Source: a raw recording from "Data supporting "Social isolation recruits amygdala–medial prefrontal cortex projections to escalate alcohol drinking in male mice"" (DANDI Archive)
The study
The authors image neurons in the basolateral amygdala or medial prefrontal cortex of male mice, before or during social isolation, in a cued two-bottle drinking task and a resident-intruder task. They ask how isolation and the amygdala-prefrontal pathway affect alcohol drinking and neural responses to alcohol and social contact.

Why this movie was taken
It is one trial of many (25 of 30) from a 10% sucrose versus water session before isolation, without optogenetic stimulation. Prelimbic cortex of freely moving mouse Cohort13b-M1-3 is imaged by one-photon miniscope through a GRIN lens; GCaMP7f brightens when a neuron is active. Left: background-filtered fluorescence, fixed contrast. Right: each pixel's rise above its 25th percentile in this clip (a difference, not dF/F). The clip runs 0 to 59.7 s in 200 frames, about 0.3 s apart, each averaging 3 raw frames. Cue light at 9.8 s signals about a minute of access to both bottles; sucrose licks: 2 at 32.2 to 32.7 s, 1 at 40.5 s; no water licks recorded. Scale not recorded; motion and bleaching uncorrected; the view may be rotated or mirrored. The excerpt was not chosen for its content and may be uneventful.

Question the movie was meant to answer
Does activity of prelimbic neurons change around the cue or the sucrose licks, and if so, when and where in the field?

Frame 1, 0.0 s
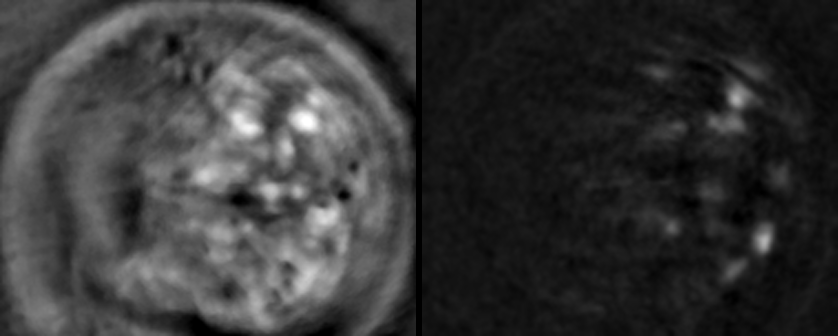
Prelimbic neurons, seen through a GRIN lens in a freely moving mouse, fire as part of a network that in other work helps link cues, reward value and action. Each spike burst opens voltage-gated calcium channels; calcium binds GCaMP7f, which brightens within a fraction of a second and fades over roughly a second, so the signal reports recent firing, smoothed in time. One-photon light also collects glow from neuropil and out-of-focus cells, so a bright patch may be one soma or several overlapping. The trial asks whether these neurons change their firing at the cue light, 9.8 s from now, or at the few sucrose licks after 32 s.

The network is already active before any cue. A handful of compact, soma-like spots stand above their own low level, the strongest being two well-separated ones near the lens margin, with weaker neighbours between them. This is probably ongoing activity tied to movement or internal state, although expectation from earlier trials is possible. The brightest cells in the filtered view scarcely appear in the difference view, so they are near their usual level, whether from steady firing or strong expression. The opposite part of the field is quiet, perhaps because few labelled cells are in focus there.

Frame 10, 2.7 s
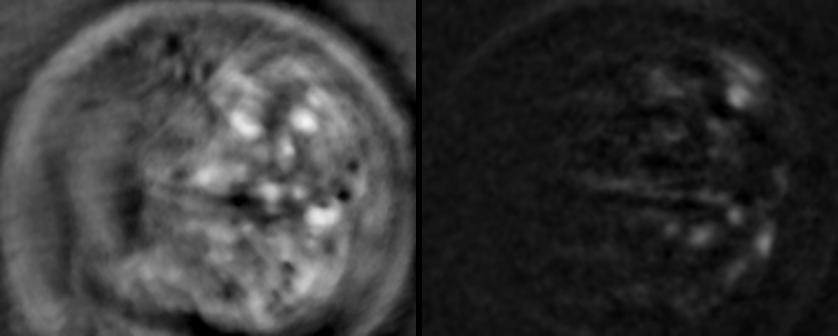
Two prelimbic neurons, or small overlapping groups, probably begin firing together late in this interval, 7 s before the cue. Two compact spots between the centre of the field and the strong cell at the lens margin are absent through 1.8 s, appear at 2.4 s and are brighter by 2.7 s. That rise over a few tenths of a second fits calcium entering during a spike burst. With no cue or lick yet, the burst is spontaneous or tied to unrecorded behaviour.

The brain also shifts slightly under the lens, turning vessel and tissue edges into thin streaks at 0.6 to 0.9 s and again at 2.4 to 2.7 s. The earlier shift was the larger and produced no such spots, which favours real activity, though motion may add to their brightness.

The two margin cells decline smoothly from the first frame, one by about a third and the other by less than a fifth. That fits calcium left by bursts before the clip being cleared, with or without sparse further spiking. The patches beside them fade too, while a blurred patch at the outer rim rises until about 2 s.

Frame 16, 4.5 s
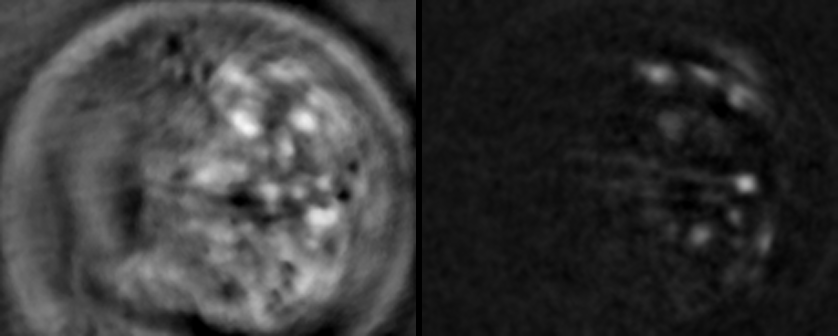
More prelimbic neurons join the ongoing activity, still over 5 s before the cue. The clearest is a compact cell between the two margin cells: undetectable at 3.6 s, it appears at 3.9 s and climbs to become the strongest rise by 4.5 s, also emerging as a new spot in the filtered view. Three steps upward suggest calcium accumulating during continued spiking, since a single brief burst would probably have peaked sooner.

One of the persistently bright cells also rises weakly at 3.9 s and then levels off, so its high baseline did not prevent further response. Toward the other margin, one patch builds gradually from about 3.3 s and an elongated neighbour joins at 4.2 to 4.5 s; these may be somata blended with neuropil, with some help from motion.

The 2.4 s pair persists, its more central member more strongly, while one original margin cell weakens. These staggered changes suggest shifting membership rather than one network-wide burst, perhaps following unrecorded behaviour.

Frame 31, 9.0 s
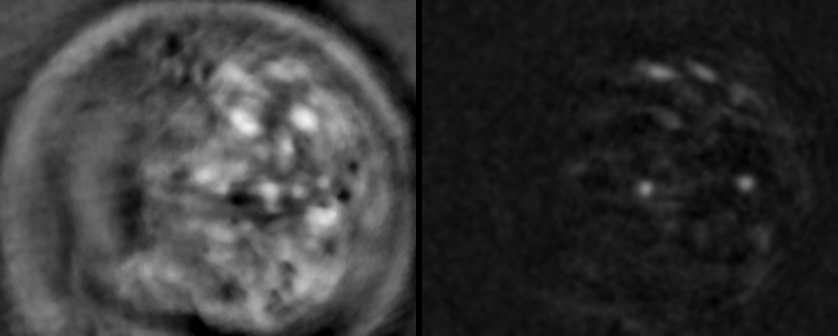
A prelimbic neuron near the centre of the field starts a new burst shortly before the cue, while the earlier ensemble winds down. Its compact spot is absent at 6.6 s, clear by 7.5 s, strongest from 7.8 to 8.4 s and slightly dimmer at 9.0 s. Because it stays small and round while its surroundings remain dark, this is probably one soma filling with calcium rather than neuropil glow. It precedes the cue, so the light cannot have triggered it; unrecorded behaviour or learned timing could have.

The cell that switched on at 3.9 s peaks at about 4.8 s and then falls smoothly, having lost about a third of its signal by 7.8 s. No step or fresh rise interrupts the decline, so it may reflect slow clearance of a large calcium load, thinning spikes, or both. The pair from 2.4 s fades almost to baseline, suggesting that its firing has largely stopped. The persistently bright cell rises again around 6.0 to 6.6 s and then subsides.

Toward the other margin, the two elongated patches peak near 5 s and then weaken, leaving an uneven, already changing baseline for the cue.

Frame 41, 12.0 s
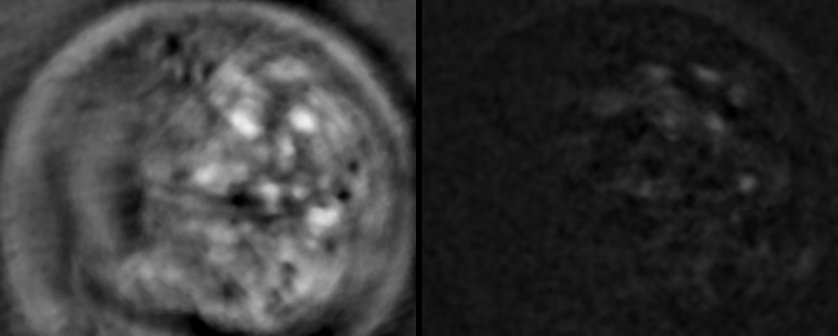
The prelimbic network shows no burst of recruitment in the first 1.5 s after the cue at 9.8 s, but a new group begins to rise about 2 s after it. Until then the cells already active keep quieting. The central neuron that fired before the cue dims from 9.0 s to about a third of its peak by 12.0 s, which fits calcium clearance after spiking stops or becomes sparse. Because its fall began before the light, the cue cannot have started it. The cell that switched on at 3.9 s fades more slowly and remains visible. The elongated patches toward the other margin also weaken, unevenly.

A small spot near the 3.9 s cell jumps up at 9.6 s, in the frame that ends around cue onset, so it is just too early to be cue-evoked. It lies where one of the 2.4 s pair fired, so that neuron has probably fired again; it fades by 12.0 s.

From 11.7 to 12.0 s a patch on the inner edge of a persistently bright cell brightens, with two faint blurred patches near the lens rim. The bright cell's opposite edge loses almost nothing, so firing explains this better than a shift. It could follow the cue through approach behaviour, or be coincidence.

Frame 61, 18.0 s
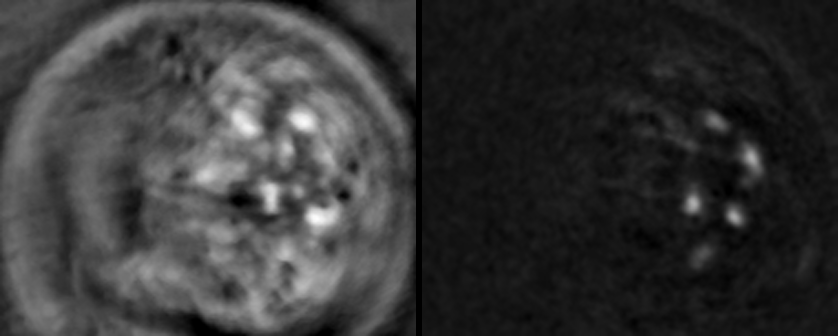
Several prelimbic neurons begin firing nearly together at about 17 to 18 s, the most synchronous recruitment so far. An elongated patch near the margin, probably overlapping somata, leads at 16.8 s; a compact cell follows at 17.1 s and a more central one at 17.4 s, which also brightens in the filtered view. Their separate, compact shapes and lack of paired dark edges favour calcium entry over motion. The compact cell sits where spots rose at 2.4 and 9.6 s, so one neuron probably fires repeatedly. Shared input is plausible, but this comes over 7 s after the cue and 14 s before the first lick, so approach or other unrecorded behaviour is as likely as a delayed cue effect.

A smaller group precedes them, and is the nearest candidate for a cue-related response. The patch beside the persistently bright cell, already rising at 12.0 s, is joined by an oblong patch from 12.3 s and a small streak nearer the field centre at 12.6 s, 2 to 3 s after the cue. The oblong patch peaks near 13.8 s and halves by about 17 s; the first patch steps up again at 15.3 s, suggesting renewed spiking, and then weakens.

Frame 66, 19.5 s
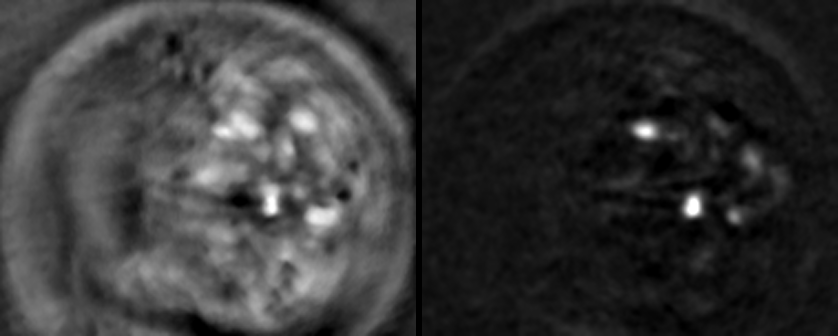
The neurons recruited together at 17 to 18 s now diverge, so a shared onset did not mean a shared burst length. The most central of them keeps climbing from 18.0 s to about 19 s and then holds, becoming the strongest response so far in this group and brightening in the filtered view too; continued spiking is probably adding calcium faster than the cell clears it. Its compact partner and the elongated patch near the margin dim gradually, as expected if their firing has slowed or stopped.

Another neuron joins late. Beside a persistently bright cell, a compact spot absent at 18.0 s appears at 18.3 s and strengthens at nearly every step to 19.5 s, also emerging as a separate spot in the filtered view. That steady climb favours a sustained burst. The brain shifts at 19.5 s, adding dark edges and streaks, but both rises precede it.

With the cue over 8 s past and the first lick over 12 s away, this staggered activity is more plausibly tied to unrecorded behaviour or internal state.

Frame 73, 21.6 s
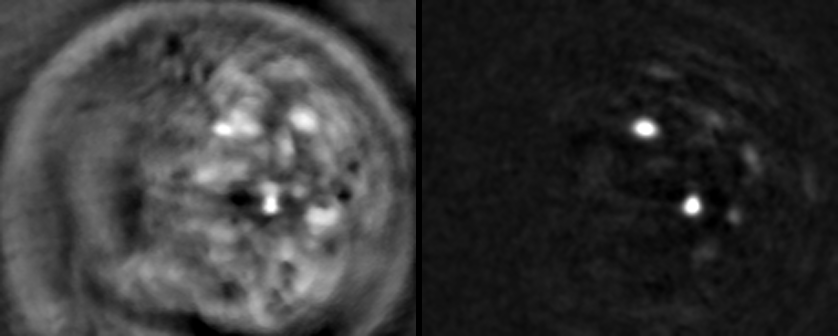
Prelimbic activity narrows mainly to two well-separated neurons that keep firing while the other members of the 17 to 18 s group quiet. The late joiner beside the persistently bright cell keeps strengthening from 19.5 s to about 20.4 s, then stays high to 21.6 s, now rivalling the central neuron. Smaller transients in this clip begin to fall within about half a second of their peak, so both cells are probably still spiking, with calcium entry roughly balancing clearance. Both are near the top of the display range, which could hide modest changes; the central cell's bright core shrinks slightly after 20.4 s, perhaps the start of its decline.

Its compact partner and the elongated margin patch keep fading slowly, which suggests sparse residual firing or slow calcium clearance. The streaks from 19.5 s vanish by 19.8 s while both strong cells remain, confirming that motion did not create them.

A faint, elongated source at the extreme rim of the lens begins to brighten from about 20.4 s, probably a cell blurred by the lens edge. Nearly 12 s after the cue and over 10 s before the first lick, this looks like sustained firing in a few cells, possibly linked to unrecorded behaviour.

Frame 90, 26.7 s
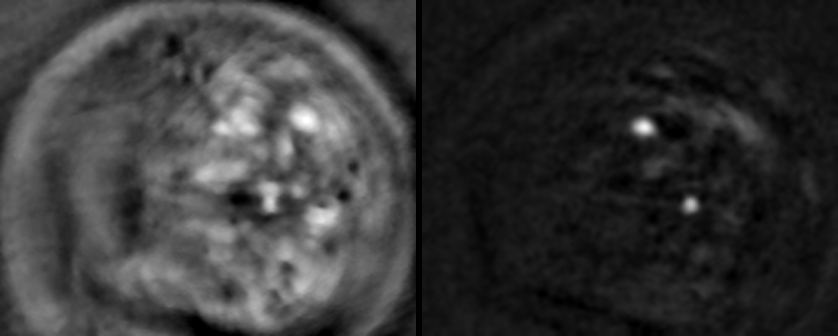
The two neurons that outlasted the 17 to 18 s group are now winding down as well, each on its own schedule, so the prelimbic network approaches the first lick, still 5.5 s away, with activity falling. The central neuron goes first, shrinking and dimming steadily from about 22.5 s to a modest spot by 26.7 s. The late joiner beside the persistently bright cell holds near the top of the display range until about 24 s and only then weakens, remaining the stronger of the two. Both fall over several seconds. Most transients in this clip take 1.5 to 4 s to halve, so a tapering of spikes is likely here, but slow clearance of a large calcium load could produce much of the tail.

The faint source at the lens rim brightens until about 23.5 s and then fades, a rise and fall like a calcium transient in a poorly focused cell. The central cell's compact partner fades almost to baseline by 24.9 s, and the elongated margin patch also fades. From 24.9 s a diffuse arc appears inside the margin, but alongside dark patches and streaks, so brain motion explains it better than new recruitment. No new compact cell clearly joins.

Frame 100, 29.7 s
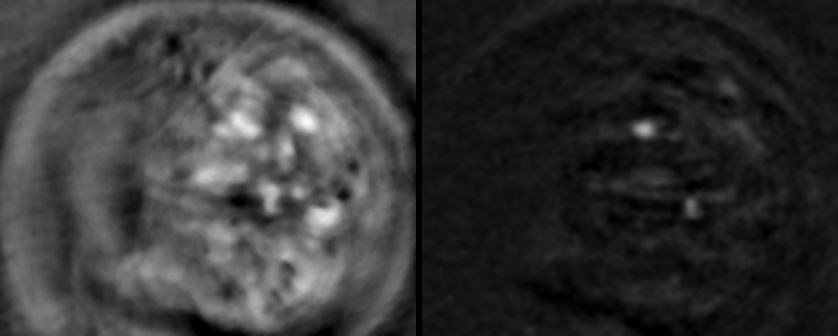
The two prelimbic neurons still active keep losing calcium signal, and no compact cell clearly joins them, so the network shows no obvious ramp 2.5 s before the first lick. The late joiner beside the persistently bright cell dims slowly from 26.7 to 29.7 s but stays the strongest response; the central neuron falls to a faint spot. Neither shows a clear fresh rise, which fits firing that thins out gradually. Slow clearance of a large calcium load, prolonged by binding to GCaMP7f itself, could give the same tail.

The diffuse arc near the margin holds its place until about 28.8 s and then fades as the tissue shifts, with streaks crossing the centre at 29.7 s. Its lasting match with a dark band at the opposite edge suggests a sustained displacement of the brain, perhaps from posture, although neuropil activity could contribute. The central cell's stretched shape at 29.7 s is probably motion too, so its final dimming is less certain.

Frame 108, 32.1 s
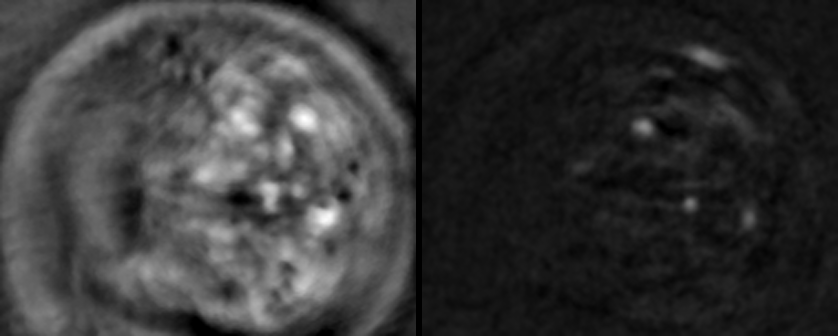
Two prelimbic sources become active in the last 1.6 s before the first lick at 32.2 s, ending the quiet spell. At the site of a persistently bright cell near the lens margin, a compact spot is absent at 30.0 s, clear at 30.6 s, strongest around 31.2 s and fading by 32.1 s, a time course that fits a short spike burst followed by calcium clearance. From about 31 s an elongated patch along another part of the margin climbs steadily to 32.1 s. It may be a cell blurred by the lens edge or neuropil, but its alignment with the rim means motion could contribute.

Both begin before the lick, so sucrose contact cannot have triggered them; approach to the spout or anticipation is possible, although similar bursts occurred earlier without licking.

The late joiner fades a little further, while the weak central neuron persists, its rounder shape at 32.1 s supporting motion as the cause of its earlier stretching. A fresh shift at 32.1 s adds a dark edge beside the late joiner.

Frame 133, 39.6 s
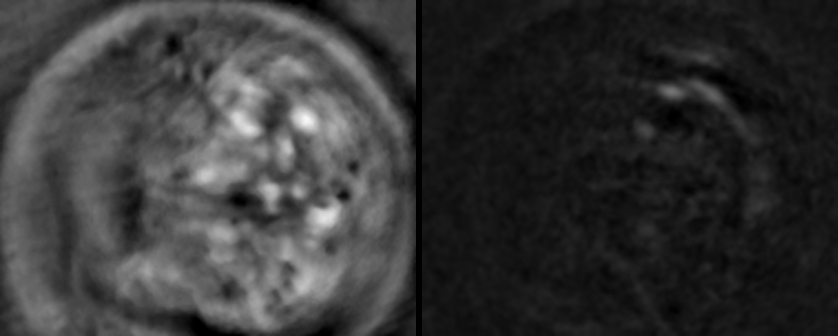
One prelimbic neuron begins a burst just after the first sucrose licks (32.2 to 32.7 s), the closest match to licking so far. Near the late joiner, a compact spot is still absent at 32.7 s, clear at 33.0 s, strongest at about 33.6 s, half as bright by 36 to 37 s and nearly gone by 38.4 s. Onset therefore falls within about half a second after the second lick, not before contact. The slow decline resembles that of other cells here, so continued spiking after onset is possible but not required. Taste, feedback from licking or reward evaluation could drive it, and with one trial coincidence remains possible.

Other activity mostly subsides. The late joiner dims but persists, the central neuron nearly reaches baseline by 38.4 s, and the cell that fired before the lick fades by 34.5 s. The elongated margin patch, rising since about 31 s, peaks around 32.5 to 33 s, then broadens and weakens over several seconds, a course that fits calcium better than motion.

An inner arc strengthens by 36.0 s, fades, and returns by 39.0 s beside dark bands, so brain motion probably contributes. A compact patch at its end, faint at 38.4 s and brighter at 39.6 s, may be a cell firing before the 40.5 s lick, but displacement could also explain it.

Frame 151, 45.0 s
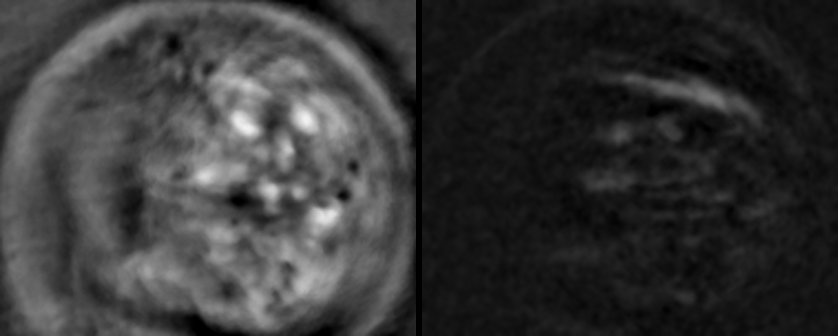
The prelimbic network shows no clear new burst at the single sucrose lick at 40.5 s, so the possible response near the first licks is not evidently repeated. One lick is a weaker event than two, and a small or out-of-focus response could be missed. A blurred patch outside the inner arc looks rounder at 40.5 to 41.4 s, but it is the fading remnant of the margin patch from the first licks.

The patch at the arc's end, which I suggested might be a cell firing before the lick, now looks more like displaced tissue: it dims by 40.5 s and returns at 42.3 s between dark bands. The small spot beside the persistently bright cell, probably the late joiner's residual calcium, lasts to 41.4 s and then weakens.

From 44.1 s the arc becomes a long band, strong by 45.0 s as streaks cross the field. Vessel landmarks barely move then, so sideways displacement alone is an unlikely cause; a focus change, neuropil or out-of-focus dendrites could contribute. Beneath the band, a compact spot jumps up at 44.7 s and holds, perhaps the first neuron to fire since just after the early licks; a second is only emerging at 45.0 s.

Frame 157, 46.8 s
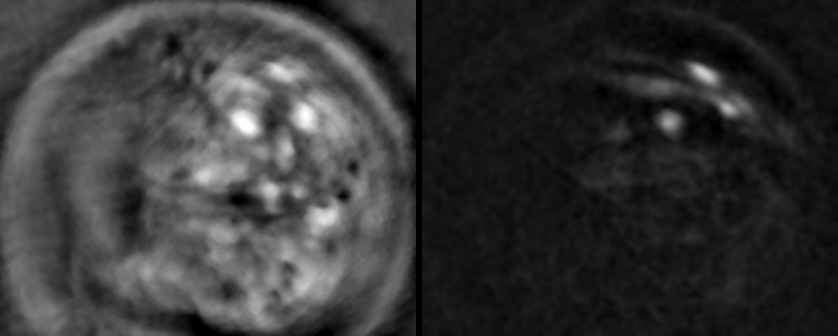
At least three prelimbic neurons, or small overlapping groups, begin firing almost together about 5 s after the last lick, the clearest recruitment since the first licks. At a persistently bright cell inside the band, a faint blur at 45.0 s becomes a compact, round spot by 45.6 s and then holds. The spot beside it, which appeared at 44.7 s, stays weak. Outside the band, an oblong source is barely visible at 45.3 s but climbs to 46.8 s and emerges in the filtered view, suggesting spiking that keeps adding calcium; it lies where an elongated patch rose from 4.2 s, so the same cell has probably fired again.

A third spot, at the band's end along the outer edge of another bright cell, is rising strongly by 45.3 s and peaks around 45.6 s before fading. The dark zone across that cell was forming before the spot appeared, and the cell loses little brightness there as the spot grows, so firing explains it better than displacement.

The first two persist or strengthen while the band and streaks fade, favouring real activity. The delay argues against a direct lick response; shared input linked to unrecorded behaviour is possible.

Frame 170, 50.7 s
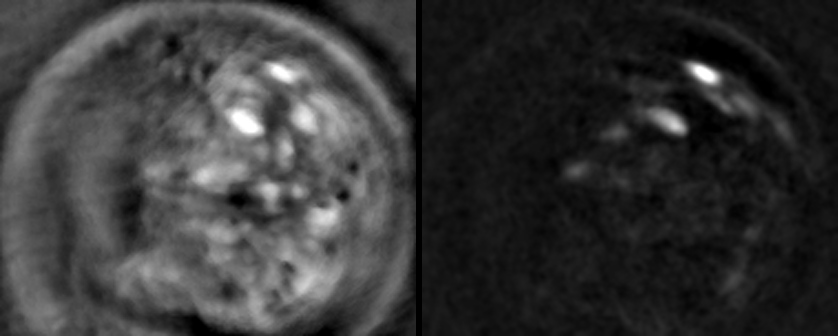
Two prelimbic sources that began firing near 45 s are re-excited together about 10 s after the last lick. The oblong source outside the band dims modestly from 47.4 to 49.5 s, then rises sharply to its strongest level by 50.7 s. The persistently bright cell inside the band holds steady, weakens slightly by 48.6 s, and strengthens from 49.5 to 50.1 s. Both also brighten in the filtered view, so a second round of spiking has probably added calcium before the first load cleared, perhaps through shared input.

The inner source changes from round to oblong as it brightens. A neighbouring neuron overlapping it may have joined, but dark areas beside both sources mean displacement could contribute to shape and brightness.

The weaker spot beside it becomes clearer by 49.5 s and persists, so it may be a modestly active cell after all. Another faint patch toward the field centre appears at 50.1 s and remains, while the band and its end spot fade. With no recorded lick nearby, unrecorded behaviour or internal state is the likelier driver.

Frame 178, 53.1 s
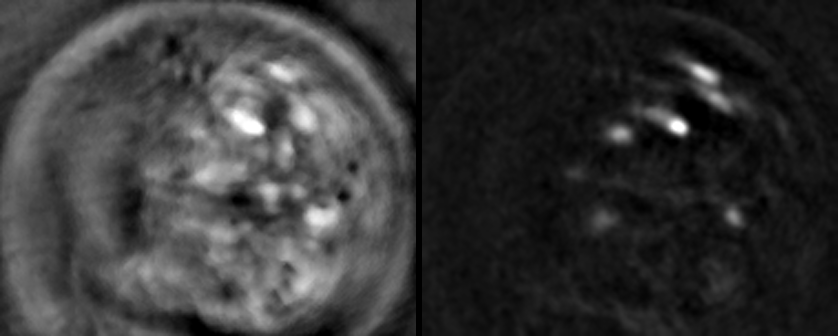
Prelimbic activity spreads to further neurons about 12 s after the last lick, while the two re-excited sources diverge. The weaker spot beside the inner source grows steadily from about 51.6 to 52.8 s into a compact, round response, so it is now better read as a neuron firing a sustained burst than as a modestly active cell. Across the field, a compact spot at another persistently bright cell switches on at 52.5 s. It lies where the central neuron's compact partner fired at 17 s, and where spots rose at 2.4 and 9.6 s, so the same neuron has probably fired again. A fainter, diffuse patch, hinted at by 52.2 s and still rising at 53.1 s, may be an out-of-focus cell or neuropil.

The inner source resolves into a bright, round core at one end and a dimmer tail, supporting two overlapping neurons with one now firing harder, although displacement could sharpen this division. The oblong source outside the band dims gradually from 51.6 s, as expected if its spiking slows, and the patch near the field centre fades. The strengthening streak between the sources borders a dark zone, so motion probably contributes there.

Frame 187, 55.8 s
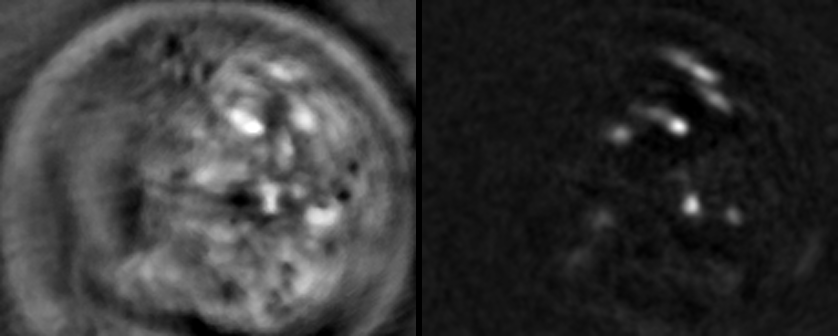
The central neuron from the 17 to 18 s group probably fires again about 15 s after the last lick, while the group recruited earlier slowly loses calcium signal. At its site, between the inner source and the spot at the persistently bright cell across the field, there is no clear signal at 54.0 s, a faint streak at 54.9 s, a weak round spot by 55.2 s and a strong one by 55.8 s. Part of a bright cluster also brightens in the filtered view. This fast, compact rise without a paired dark edge favours spiking in one soma over motion. The preceding streak could be a dendrite, neuropil or a neighbouring cell; it is too faint to tell. The compact partner across the field, which switched on with it at 17 s, this time led by over 2 s and is already fading.

The inner source's round core stays bright with only slight dimming, so it is probably still firing. The round neuron beside it and the oblong source outside the band fade gradually, and the diffuse patch peaks near 53.7 s and then fades, consistent with slowing spiking. Recruitment remains staggered, and no recorded lick explains it.

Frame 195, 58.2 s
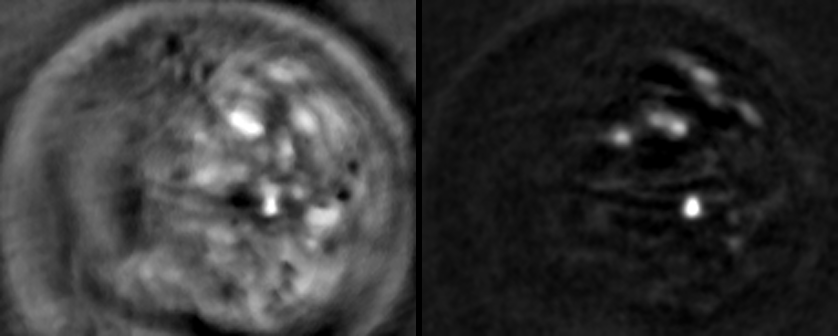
The central neuron, which started again near 55 s, becomes the strongest current response, about 17 s after the last lick. Its compact spot brightens from 55.8 s and holds near the top of the display range to 58.2 s; in the filtered view its part of the bright cluster climbs until about 57.2 s and has slipped back slightly by 58.2 s. A rise lasting over 2 s needs repeated spiking to keep adding calcium, so the burst was probably sustained and is now easing, with display saturation hiding the early decline.

The round neuron beside the inner source reverses its fade, brightening from 56.1 to 56.7 s and then dimming slightly. This precedes the streaks at 57.9 s, so a second, smaller burst is likely.

The inner source's core dims slowly while its tail strengthens from about 57.0 s. The overlapping neighbour may be firing, but dark zones deepen around it, so displacement probably contributes, as it does to the new streak near the margin. The spot across the field and the diffuse patch fade further.

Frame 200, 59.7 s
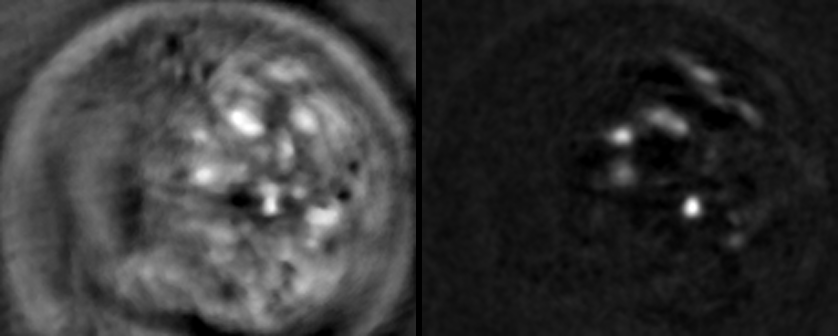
The prelimbic ensemble is still recruiting as the clip ends, 19 s after the last lick. Next to the round neuron beside the inner source, a broad patch appears by 58.8 s and strengthens to 59.7 s, while an already bright cell there gains a sharper core in the filtered view. The streaks are fading meanwhile, so this is probably a slow calcium rise in a soma blurred by depth or neuropil. Across the field toward the margin, a small compact spot also switches on at 58.2 s, holds to about 58.8 s and starts to fade. The round neuron brightens again until about 59.1 s, supporting renewed spiking. The strongest neuron stays bright with a slightly smaller core as its decline continues, while the inner source's core dims toward the level of its tail.

Across this trial, activity is staggered and mostly confined to one half of the field. No burst follows the cue immediately, although a small group rises about 2 s later, and the one possible response just after the first licks does not evidently recur at the third. Linking either event to firing needs the other trials and motion correction.

